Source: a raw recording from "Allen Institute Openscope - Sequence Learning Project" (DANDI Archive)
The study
Head-fixed mice on a running wheel passively watch three 2 s natural movie clips (A, B, C) while four visual cortical areas are imaged at two depths each, in random-order sessions before and after training on a fixed A-B-C sequence. It asks whether cortical neurons come to predict a learned sequence, and whether this is common to several areas.

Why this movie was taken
It is one excerpt of many recordings, not chosen for its content, from a random-order session with no earlier training on record, 47 min in. Awake female mouse 688425, 142 days old, Cux2-CreERT2;Camk2a-tTA;Ai93; two-photon imaging of anteromedial visual cortex (AM), 275 µm deep. GCaMP6f in upper-layer excitatory neurons brightens when a cell fires. Left: fluorescence, fixed contrast. Right: same field as dF/F against each pixel's median in this clip, 0% black to +125% white, so steady brightness does not show. Flickering speckle is noise. Clips or grey screen change every 2 s (grey from 0.8, 14.9, 20.9, 42.9 and 48.9 s); 3 s mean running speeds are 5-25 cm/s. 142 frames, about 0.42 s apart, 0-59.32 s; four raw frames averaged per frame, motion-corrected, cropped, shrunk and smoothed. Pixel 1.21 µm; a single plane, possibly rotated or mirrored.

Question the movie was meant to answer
Which cells, if any, change brightness, when, and does this relate to the clips, grey screen or running?

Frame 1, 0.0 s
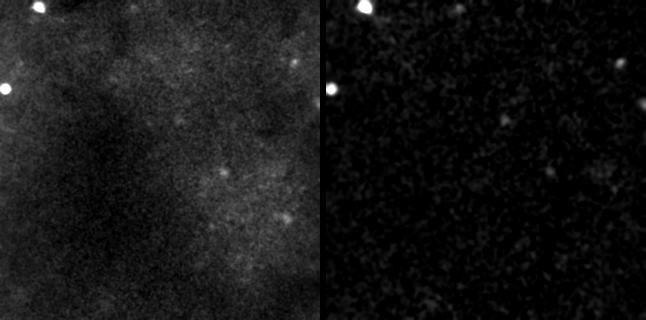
The excitatory neurons filmed here lie 275 µm deep in AM, a higher visual area that in other work carries both visual and running-related signals. When one of them spikes, calcium enters through voltage-gated channels and binds GCaMP6f, which brightens within roughly a hundred milliseconds and fades over several hundred as calcium is cleared. Each cell's fluorescence is therefore a smeared record of its recent firing. The experiment asks whether such cells merely respond to the clips or come to predict a learned order; with clips in random order and no earlier training on record, this session can show only the untrained baseline.

The population is sparsely active now, as upper-layer cortex usually is. Two cells along one side of the field are saturated in both fluorescence and dF/F, so they are far above their own medians and have probably just fired bursts. About four others are weakly raised. One cell in the brighter neuropil is visible in fluorescence but absent from dF/F, so it sits near its usual level. The broad dim region probably lies beneath a surface vessel rather than being silent tissue. A clip is still on until grey begins at 0.8 s, but one frame cannot tie this firing to the clip or to running.

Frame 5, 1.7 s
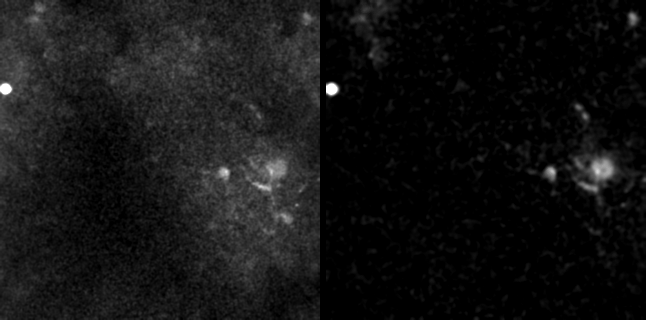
Activity passes from one small set of neurons to another around the switch to grey at 0.8 s, with no population-wide surge. One of the two initially saturated cells decays steadily to near baseline, as expected when firing stops and calcium is cleared. The other dips at 0.4 s but saturates again, so it probably fired anew. A cell at the opposite edge and one near the upper-right corner flare at 0.4 s, late in clip B, and fade; another, by the dim region, peaks at 0.8 s and is gone by 1.7 s.

After grey begins, a large body in the brighter neuropil climbs from 1.3 to 1.7 s, together with nearby thin processes. It is nearly 30 µm across, about twice the width of ordinary somata here, so it is probably not a single soma in focus. A neuron just outside this plane, seen blurred with its dendrites, is more likely, although a knot of neurites is possible. A small neighbour of ordinary soma size also rises at 1.7 s, as do a faint soma and neuropil beside the fading upper-edge cell.

These later rises could be responses to clip offset or the grey screen, but running or spontaneous firing would also fit; one transition cannot decide.

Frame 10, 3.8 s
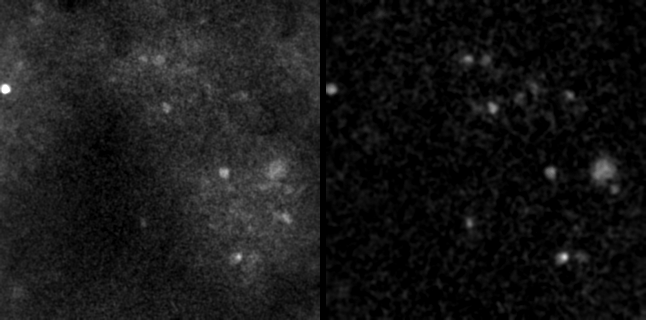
The active set changes again, and this time several neurons rise nearly together. The grey screen should end near 2.8 s. One small cell beside the large body and another, fainter one have risen by 3.4 s. By 3.8 s about half a dozen scattered cells have brightened, mostly in the upper neuropil and lower field. This clustering about 1 s into clip C suggests visually driven firing, with different cells perhaps preferring later moments of the clip, but a running change could also recruit them. The diffuse signal also lifts by about 5%, perhaps neuropil input or stray screen light.

The cells active during grey wind down. The large body peaks around 2.1-2.5 s and then fades, while its small neighbouring soma peaks at about 2.5 s and fades more slowly at first. The thin processes have nearly vanished by 2.9 s, well before the large body. If they are dendrites of the same out-of-plane neuron, their high surface-to-volume ratio would clear calcium faster. The persistently bright edge cell also declines.

A faint cell within the dim region supports shadowing rather than silent tissue.

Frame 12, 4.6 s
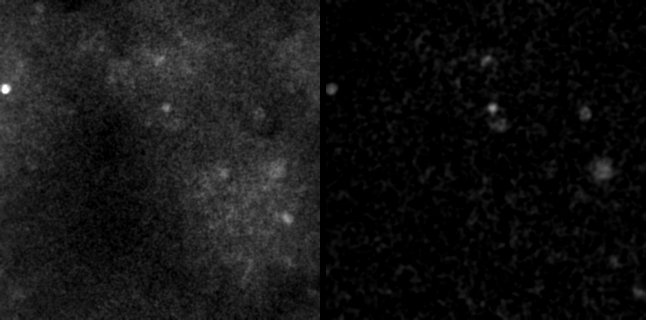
Most of the neurons that rose together at 3.8 s fall silent while the clip should still be on (until about 4.8 s), so they did not fire throughout it. The lower-field pair dims by 4.2 s and is gone by 4.6 s, as expected of GCaMP6f after a brief burst. The cell near the large body and the one in the dim region fade as quickly.

Other cells take over. An upper-neuropil soma, moderately raised at 3.8 s, peaks at 4.2 s, about 1.4 s into clip C. Another goes from faint to saturated at 4.2 s, then halves by 4.6 s, while two ring-shaped somata, probably with unlabelled nuclei, emerge at 4.6 s. This relay could reflect tuning to successive moments of the clip, but only repeats of the clip could separate that from spontaneous firing or running. The diffuse signal also drops, so any steady stray light cannot explain its earlier lift.

The large body fades far more slowly. Its parent neuron is probably still firing at a low rate or clearing a heavy calcium load.

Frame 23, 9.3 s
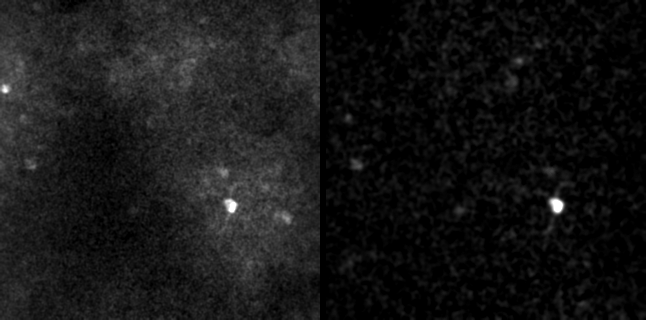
One neuron in the brighter neuropil now dominates, and each of its three bouts begins soon after a clip switch. It appears by 5.5 s, peaks at 5.9 s, dims by 6.7 s, rises again at 7.2 s, peaks at 7.6 s, falls low at 8.4 s and is saturated once more at 9.3 s. A brightening that returns after such a fall needs fresh calcium entry, so these are new bursts. Each rise is first seen about 0.3-0.7 s after the onset of a clip (B near 4.8 s, C near 6.8 s, A near 8.8 s). A response to early features of all three clips would fit, although running or chance could still explain three cases. At 9.3 s a thin process leaves its soma, probably a dendrite filled by strong firing.

Other cells take brief turns. A pair near the upper-right corner is up from 5.9 to 6.7 s, late in B, and gone by 7.6 s. The upper-neuropil soma that peaked at 4.2 s fires again at 8.0-8.4 s, so it has now fired about 1.2-1.4 s into both C clips. The edge cell surges at 5.5 and 7.6 s.

The large body's signal decays smoothly past the 4.8 s switch to about its starting level by 7.6 s, which suggests slow clearance or dwindling firing rather than a clip-locked response.

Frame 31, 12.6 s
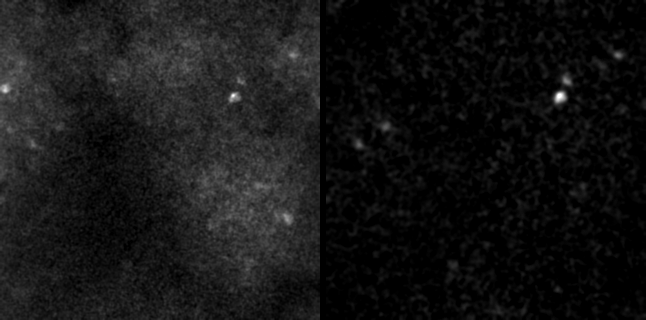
The dominant neuron stops bursting, which weakens the idea that it fires once per clip. It is still saturated at 9.7 s, falls low by 10.5 s and shows only a faint bump during the next clip. That clip, from about 10.8 s, is B, during which the cell burst strongly at 5.5 s. Clip content alone therefore does not set its response: its gain varies between repeats, or its earlier bouts were partly spontaneous or running-related.

Other neurons keep the relay going without a collective response to the switch. A cell bordering the dim region is up from 9.7 to 11.4 s and then weakens. Its activity spans the switch, so it follows neither clip's boundaries, and so long a signal probably needs repeated spikes. Two cells at the field's edges are up at 10.5 s and gone by 11.4 s.

Late in B, one member of the upper-right pair is up from 11.8 to 12.6 s, as it was late in the previous B, while its partner barely rises. Two other adjacent somata emerge together at 12.2 s and strengthen by 12.6 s, one much more strongly. They may share input, but a single joint event could be coincidence.

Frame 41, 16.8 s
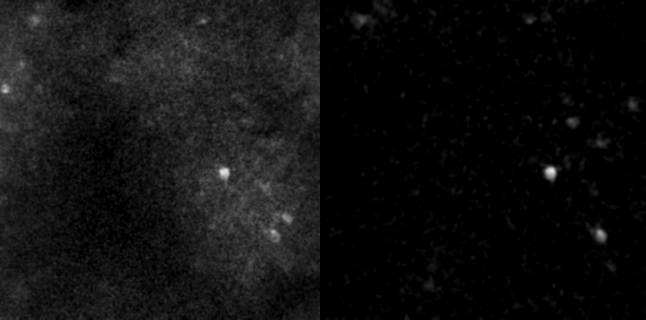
Firing keeps passing between small groups of neurons, and the grey screen at about 14.9 s neither silences the population nor drives it all together. The adjacent pair is almost gone by 13.5 s. In the next clip, B again, a corner cell takes over at 13.5 s and fades by 14.7 s. The upper-right pair is up by 13.9-14.3 s, so at least one member has now fired 1-2 s into three successive Bs, which suggests a late feature of B. A neighbouring soma, a weaker upper cell and one bordering the dim region are also bright at 14.7 s, so the grey screen cannot have triggered them.

During grey, the cell by the dim region drops sharply by 15.6 s, while the neighbouring soma stays bright until 15.6 s and fades by 16.0 s. A lower cell is up at 13.5 s, low at 13.9 and 14.7 s, and up again by 15.1 s, so it fires in both conditions.

About 1 s into grey, the faint soma and neuropil beside the upper-edge cell brighten (16.0-16.4 s), as they did in the first grey. By 16.8 s two somata in the brighter neuropil light up, and one is the small soma that rose in that first grey. Two repeats make a grey or offset response plausible, but spontaneous activity or running remains possible.

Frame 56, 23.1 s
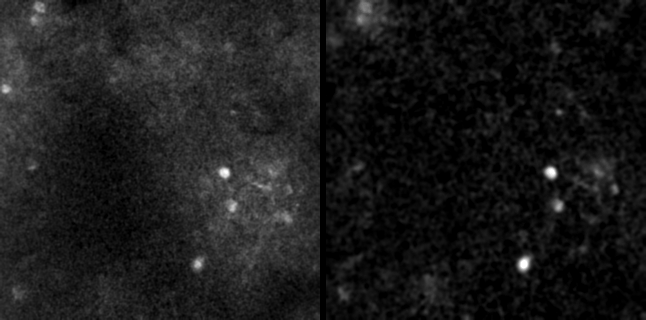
The small soma in the brighter neuropil that fired in the first two greys bursts again in the third, so a link to grey looks stronger. It falls by 18.1 s, rises again at 18.5-18.9 s across a switch between clips, almost disappears by 20.6-21.0 s, then climbs from 21.5 s to near saturation by 21.9 s. Each rebound needs new spikes. Because it also fired once during clips, grey is not its only trigger, and running or intrinsic bursting could contribute.

The population is quietest around 20.2 s, late in a clip. At 21.0 s a cell bordering the dim region flares, probably too soon to be driven by grey, and is gone by 21.9 s.

During grey a strong lower cell rises from 22.3 s, and by 22.7 s the upper-left soma and its neuropil brighten for the third grey running. The processes of the large body seen in the first grey also reappear, much more weakly.

At 23.1 s, just after clip A begins, the whole field is about 6-9% brighter for roughly one sample. Neuropil input, stray screen light or both could cause this. The earlier dominant neuron, below the bursting soma, fires too. It has fired at the start of all three A clips so far, weakly at 19.4 s, which suggests an onset feature of A.

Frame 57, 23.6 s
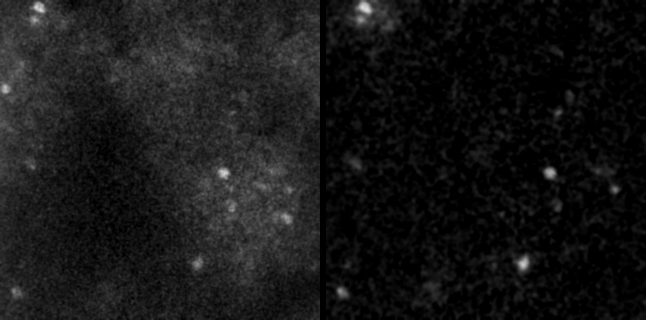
The group of neurons that lit up around the end of grey is already splitting: most cells in the brighter neuropil stop firing or slow down, while cells at the opposite edge become more active. The repeatedly bursting soma drops from saturation to a moderate level, its neighbour below fades almost to its median, and the strong lower cell dims but stays clearly raised. Falls this size within 0.4 s fit GCaMP6f clearing calcium after brief bursts. The thin processes and diffuse patch fade too, so that recruitment was short-lived.

Meanwhile one soma of the upper corner pair climbs to saturation and a lower corner cell brightens, which needs further calcium entry. These increases come about 0.2-0.7 s after the clip should have begun, a plausible delay for a visual response. However, both cells were already weakly up at 23.1 s, so running or spontaneous firing remains possible. The staggered timing argues against a single synchronous onset response.

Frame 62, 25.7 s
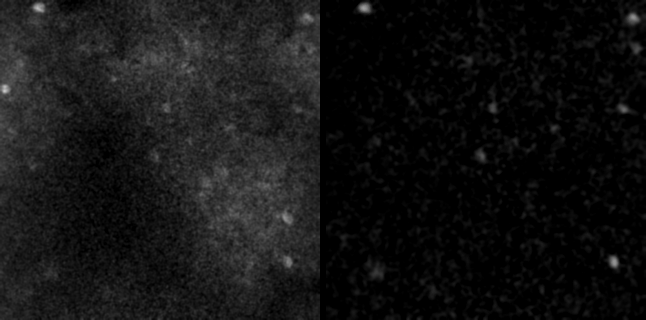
Firing shifts from the brighter neuropil to a few scattered neurons, two of which stay active across the clip switch near 24.9 s. The repeatedly bursting soma and the strong lower cell decay smoothly to near their medians by 24.8 s, as expected when spiking stops and calcium is cleared. A neighbour of the bursting soma flares at 24.0 s and is gone by 24.8 s.

The upper corner soma stays saturated until 25.2 s while its partner fades, so the pair does not fire as a unit. A cell in the opposite upper corner builds from 24.0 s to saturation at 24.8-25.2 s. Both probably keep spiking, and both drop by 25.7 s. They could be following the late part of one clip, with calcium outlasting it, or a bout of running.

A cell bordering the dim region is up at 24.0 s, weak at 24.4 s, then saturated at 25.2 s, so it fires again. Because this rise is already under way at 24.8 s, the new clip probably did not start it. A lower cell flares at 25.7 s, late enough to be a visual response, but one event cannot show that.

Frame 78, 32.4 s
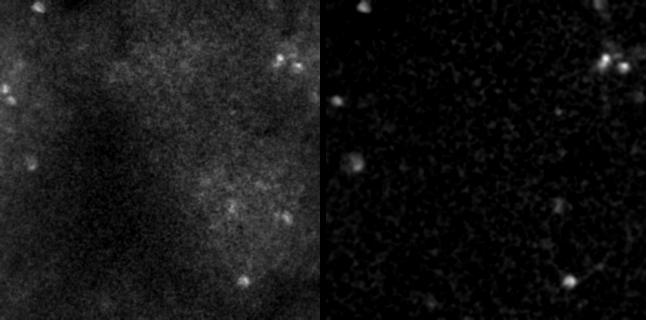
The network first narrows to very few active neurons, then repeats a pattern late in three successive B clips. By 26.9 s most earlier transients, including the lower cell's flare, have faded. The edge cell rises from baseline in the same 0.4 s sample as the 26.9 s switch, so the order is unresolved, and it stays saturated at 27.8 s. An upper-edge cell that had fallen silent then joins it. Thin processes leave both somata at their bright moments, probably dendrites filled by strong firing.

A tight cluster near the upper-right corner fires at 28.2-28.6 s, 29.9-30.7 s and 32.4-32.8 s. Its somata vary in strength, but the group rises about 1.0-1.5 s into each of these Bs. At least one member did so in three earlier Bs as well, so a late feature of B probably drives them, and chance is now an unlikely explanation. A lower cell joins at 28.2 s, still within the first B, and its rebounds at 30.3 and 32.4 s follow the same schedule.

Not all firing fits this pattern. The earlier dominant neuron bursts at 29.4-29.9 s, early in the second B but not in the B clips before and after it, so its response to B is unreliable. Several cells around the dim region flare briefly between the cluster's episodes.

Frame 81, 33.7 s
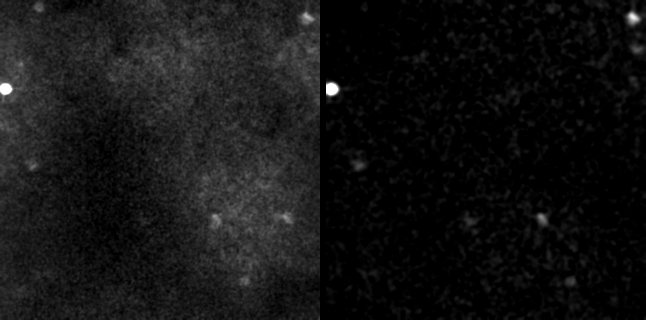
The active set turns over around the clip switch near 32.9 s, but neurons leave and join at different times. The tight cluster is already dimming at 32.8 s and gone by 33.2 s, so its firing stopped before the new clip could have ended it. The lower cell peaks at 32.8 s and then decays, and the soma bordering the dim region fades more slowly.

By 33.2 s three well-separated neurons have newly risen. An edge cell goes from near its median to saturation, so it probably fired a strong burst. The short process beside it, probably a dendrite, is nearly gone by 33.7 s while the soma stays saturated, as expected if thin branches clear calcium faster. An upper corner cell also stays bright, whereas a soma in the lower neuropil dims by 33.7 s, suggesting a briefer burst.

Rises about 0.3 s after the switch fit a visual onset response in these few cells, but a running change or coincidence could produce them too.

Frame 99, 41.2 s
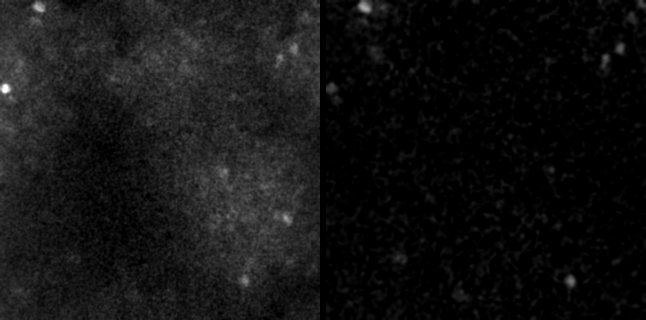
The network stays sparse, and several neurons now fire at moments of a clip they have favoured before. At 34.1 s the upper-neuropil soma fires 1.2 s into clip C, as it has in all four earlier Cs. The dominant neuron saturates at 35.3 s, just after A begins near 34.9 s, and has now risen at the start of every A so far. The upper-right cluster is active again late in B, at 37.9-38.3 s and 40.4-41.2 s, although one member also fired through much of the intervening A. In other work on V1, neurons respond to natural movies in sparse, precisely timed episodes (PMC8397750), and AM appears to do the same here.

A lower soma, weak at 33.7 s, is up at 36.2 s, low at 37.4 s and saturated at 38.3-38.7 s. It dims by 39.5 s and rebounds at 40.4 s. Each rebound needs new spikes, and the rises come about 1.0-1.3 s into each clip, so this is a late-clip pattern rather than an onset response. A thin process beside it at 38.7 s is probably its dendrite, filled by a strong burst.

The edge cell is saturated at 33.7 and 34.9 s, then winds down by 37.4 s. It saturates again at 39.1 s, just after B begins, and is already fading at 40.0 s; the upper corner and upper-edge cells follow by 39.5 s. Shared visual or running-related input could recruit them.

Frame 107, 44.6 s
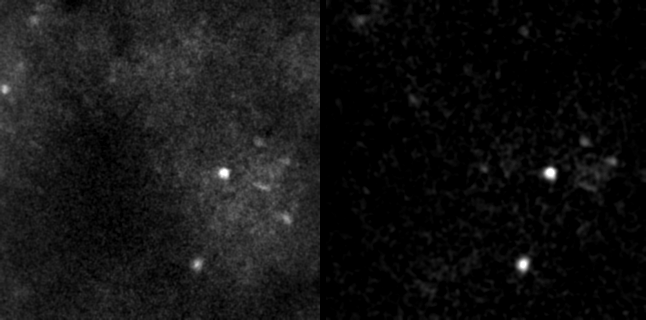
The network nearly falls silent late in clip C, then a few neurons fire strongly during the grey screen (from 42.9 s). The upper-edge cell, the corner cells and the lower cell have mostly decayed by 42.5 s. The upper-neuropil soma that fired in the five earlier Cs stays silent in this one, so even a well-timed response can fail. A cell bordering the dim region flares at 41.7 s, then fades slowly across the switch, so grey did not start or abruptly stop it.

The small soma in the brighter neuropil, barely raised at 42.9 s, is clearly up by 43.3 s and near saturation at 44.2 and 44.6 s, which suggests sustained spiking. It is the same soma that fired in all three earlier greys. The lower soma that fired in the third grey starts again at 43.8 s and saturates by 44.2 s. The upper-left soma and its neuropil, also active in every earlier grey, brighten from 43.3 s. Weaker neighbours, a short process and a diffuse patch follow, probably dendrites or local neuropil.

Four repeats in the same cells make a response to grey or to clip offset likely. The lags still differ, and the mouse ran in all four greys (3 s means of roughly 14-25 cm/s), so grey alone may not be sufficient.

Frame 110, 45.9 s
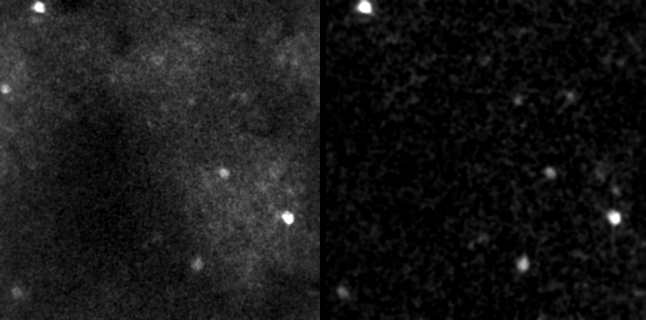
The active set hands over as grey gives way to clip C near 44.9 s. The two somata that fired during grey wind down separately: the one in the brighter neuropil is dimmer by 45.4 s, while the lower one stays near saturation until then and weakens by 45.9 s. This fits spiking that stops or slows around the switch, but calcium decay blurs the exact time.

The curved process and diffuse patch peak at 45.0 s and largely fade by 45.4 s. They began rising in grey, so the clip did not start them. They have the same layout as the large body and processes that lit up in the first grey, so the same out-of-plane neuron has probably fired again. As before, the small soma beside it started earlier in the same grey; the two may share input, or this could be coincidence.

Two distant neurons then fire strongly. A right-edge soma near its median at 45.0 s and an upper-left corner cell both rise by 45.4 s and saturate by 45.9 s, about 1 s into the clip. Several weaker cells are also up at 45.4 s, and the diffuse signal lifts, much as happened in the C that followed the first grey. Shared visual drive is plausible, but running or coincidence remains possible.

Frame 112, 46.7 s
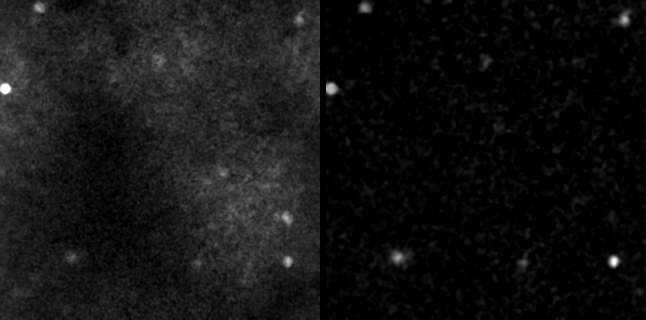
The two distant neurons that fired together at 45.9 s stop separately, and others take over before the next clip is due (about 46.9 s). The right-edge soma falls from saturation to a weak signal by 46.3 s, as expected after a brief burst. It stays visible in fluorescence at 46.7 s while its dF/F is near zero, so its resting signal is simply high. The upper-left cell stays strong until 46.3 s and then dims, probably because it spiked longer. Any shared drive therefore did not set how long each fired.

The upper-neuropil soma flares at 46.3 s, 1.4 s into clip C, and is fading by 46.7 s. Having done so in six of the seven Cs so far, and in no other clip at that lag, it probably responds to a late feature of C.

A soma just below the right-edge cell and a cell at the lower border of the dim region are weakly up at 46.3 s and stronger at 46.7 s, so their firing builds. The left-edge cell and an upper-right corner cell join only at 46.7 s. These four rise about 1.4-1.8 s into the clip, so the coming switch cannot have triggered them. A late clip feature, running or spontaneous firing remains possible.

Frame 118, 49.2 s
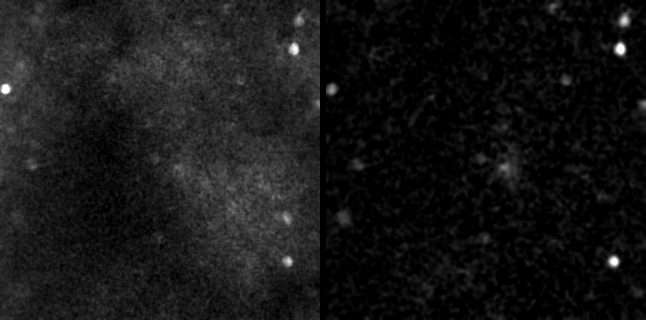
The dominant neuron of the brighter neuropil fires strongly after clip B begins near 46.9 s. It goes from baseline at 46.7 s to near saturation at 47.1 s, stays high until 48.0 s and is gone by 48.8 s, so it probably spiked repeatedly early in the clip. The same neuron has risen within about 0.7 s of all four As so far, of two earlier Bs and of one C, so an onset-related drive that is reliable for A and variable for B is likely. Its two lobes may be touching cells.

The upper-right cluster fires weakly late in this B, at 48.4 s, which again matches its preferred moment. The left-edge cell, already rising at 46.7 s, is saturated from 47.1 to 48.4 s, with faint processes, probably dendrites, beside it at 47.1 s. The lower-right soma decays almost to its median by 48.0 s but is strong again by 48.8 s, so it fires a new burst that grey, starting at 48.9 s, probably did not trigger. A cell higher on the right edge also rises before grey.

By 49.2 s a soma below the upper-right corner cell saturates, the corner cell returns, and a diffuse patch, probably local neuropil, brightens beside the dim region. This could be a response to clip offset or grey, but its timing so close to the switch leaves running or spontaneous firing possible.

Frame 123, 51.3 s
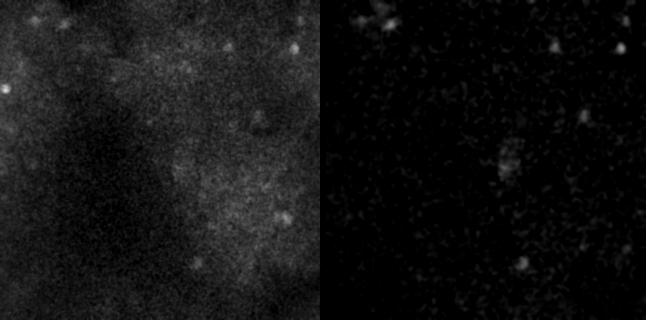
The small soma that fired in all four earlier greys stays silent throughout this one, whereas the upper-left soma and its neuropil brighten again by 49.6 s, as in every grey so far. The two therefore respond by different rules. The mouse runs slowly here, with a 3 s mean near 6 cm/s around this grey against about 14-25 cm/s around the others, so the small soma may need running as well as grey, although one failure could be chance.

Other firing winds down. The lower-right soma decays from saturation at 49.6 s to near its median by 50.9 s, while its neighbour is weakly raised from 49.6 to 50.5 s. The soma below the upper-right corner cell stays saturated until 50.5 s and fades more slowly, so it probably kept spiking during grey. A small cell beneath it flares at 50.5 s and is nearly gone by 50.9 s. The diffuse patch by the dim region persists throughout, often with a brighter core, so an active neuron just outside this plane now seems as likely as local neuropil.

By 51.3 s, after clip B begins near 50.9 s, an upper-left soma, an upper cell, a right-hand cell and a lower cell have newly brightened. The roughly 0.4 s delay fits clip onset drive, but running or coincidence remains possible.

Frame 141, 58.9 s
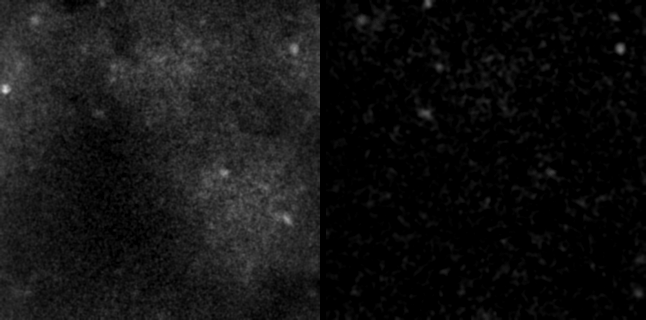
The population stays sparse to the end of this stretch, but several neurons again fire at moments of a clip they have favoured. The upper-right cluster, almost silent in the B from 50.9 s, fires at 54.3-54.7 s, late in the next B. The dominant neuron rises at 55.1 s, just after A begins near 54.9 s, so it has now answered every A; a delay of about 0.2 s is long enough for a visual response. The upper-neuropil soma fires at 58.1-58.5 s, again 1.2-1.6 s into C. Such consistency across repeats is hard to explain by spontaneous firing.

Other firing keeps its own time. A left-hand soma saturates at 52.6 s, 1.7 s into B, and fades by 53.9 s. A cell high on the right edge rises over the same period and stays saturated longer. A cell at the tip of the dim region is up at both times, so its activity spans the switch. Upper-right corner cells are also up at 55.1 s.

A lower soma bursts at 55.5 s with a thin process, probably its dendrite, and is fading by 56.8 s. The small grey-active soma rises by 56.8 s, just before C begins, peaks at 57.6 s and is low by 58.9 s, so the new clip did not start it. The curved process beside it at 56.4 s may belong to another neuron. The diffuse patch had largely faded by 52.2-52.6 s.

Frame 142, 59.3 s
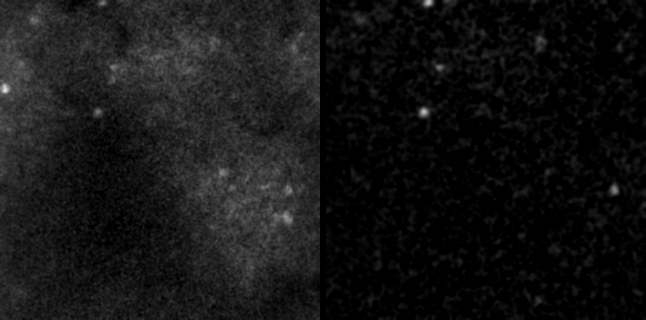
One small set of neurons gives way to another around the switch from one C to the next near 58.9 s, again without a population-wide response. The upper-right soma, clearly up at 58.9 s, is almost at its median by 59.3 s, so it probably fired only a brief burst that ended around the switch. The small grey-active soma finishes decaying.

Meanwhile a soma on the far side of the brighter neuropil rises from baseline, about 0.4 s into the clip, which fits an onset response. The cell at the tip of the dim region strengthens too, but it was already weakly up at 58.9 s, so the clip may not have started its firing. The upper-edge cell stays active across the switch.

Over the whole minute most neurons fire in brief bouts with no clear link to the screen, but a few do follow it. One fires late in C in seven of eight complete presentations, a corner cell fires late in B in nine of eleven, and the dominant neuron rises at the start of all five As. One site brightens in all five greys, and one soma in four. The fixed lags and low response to other clips make chance an unlikely explanation. Whether running shapes these responses still needs a finer trace than 3 s means.

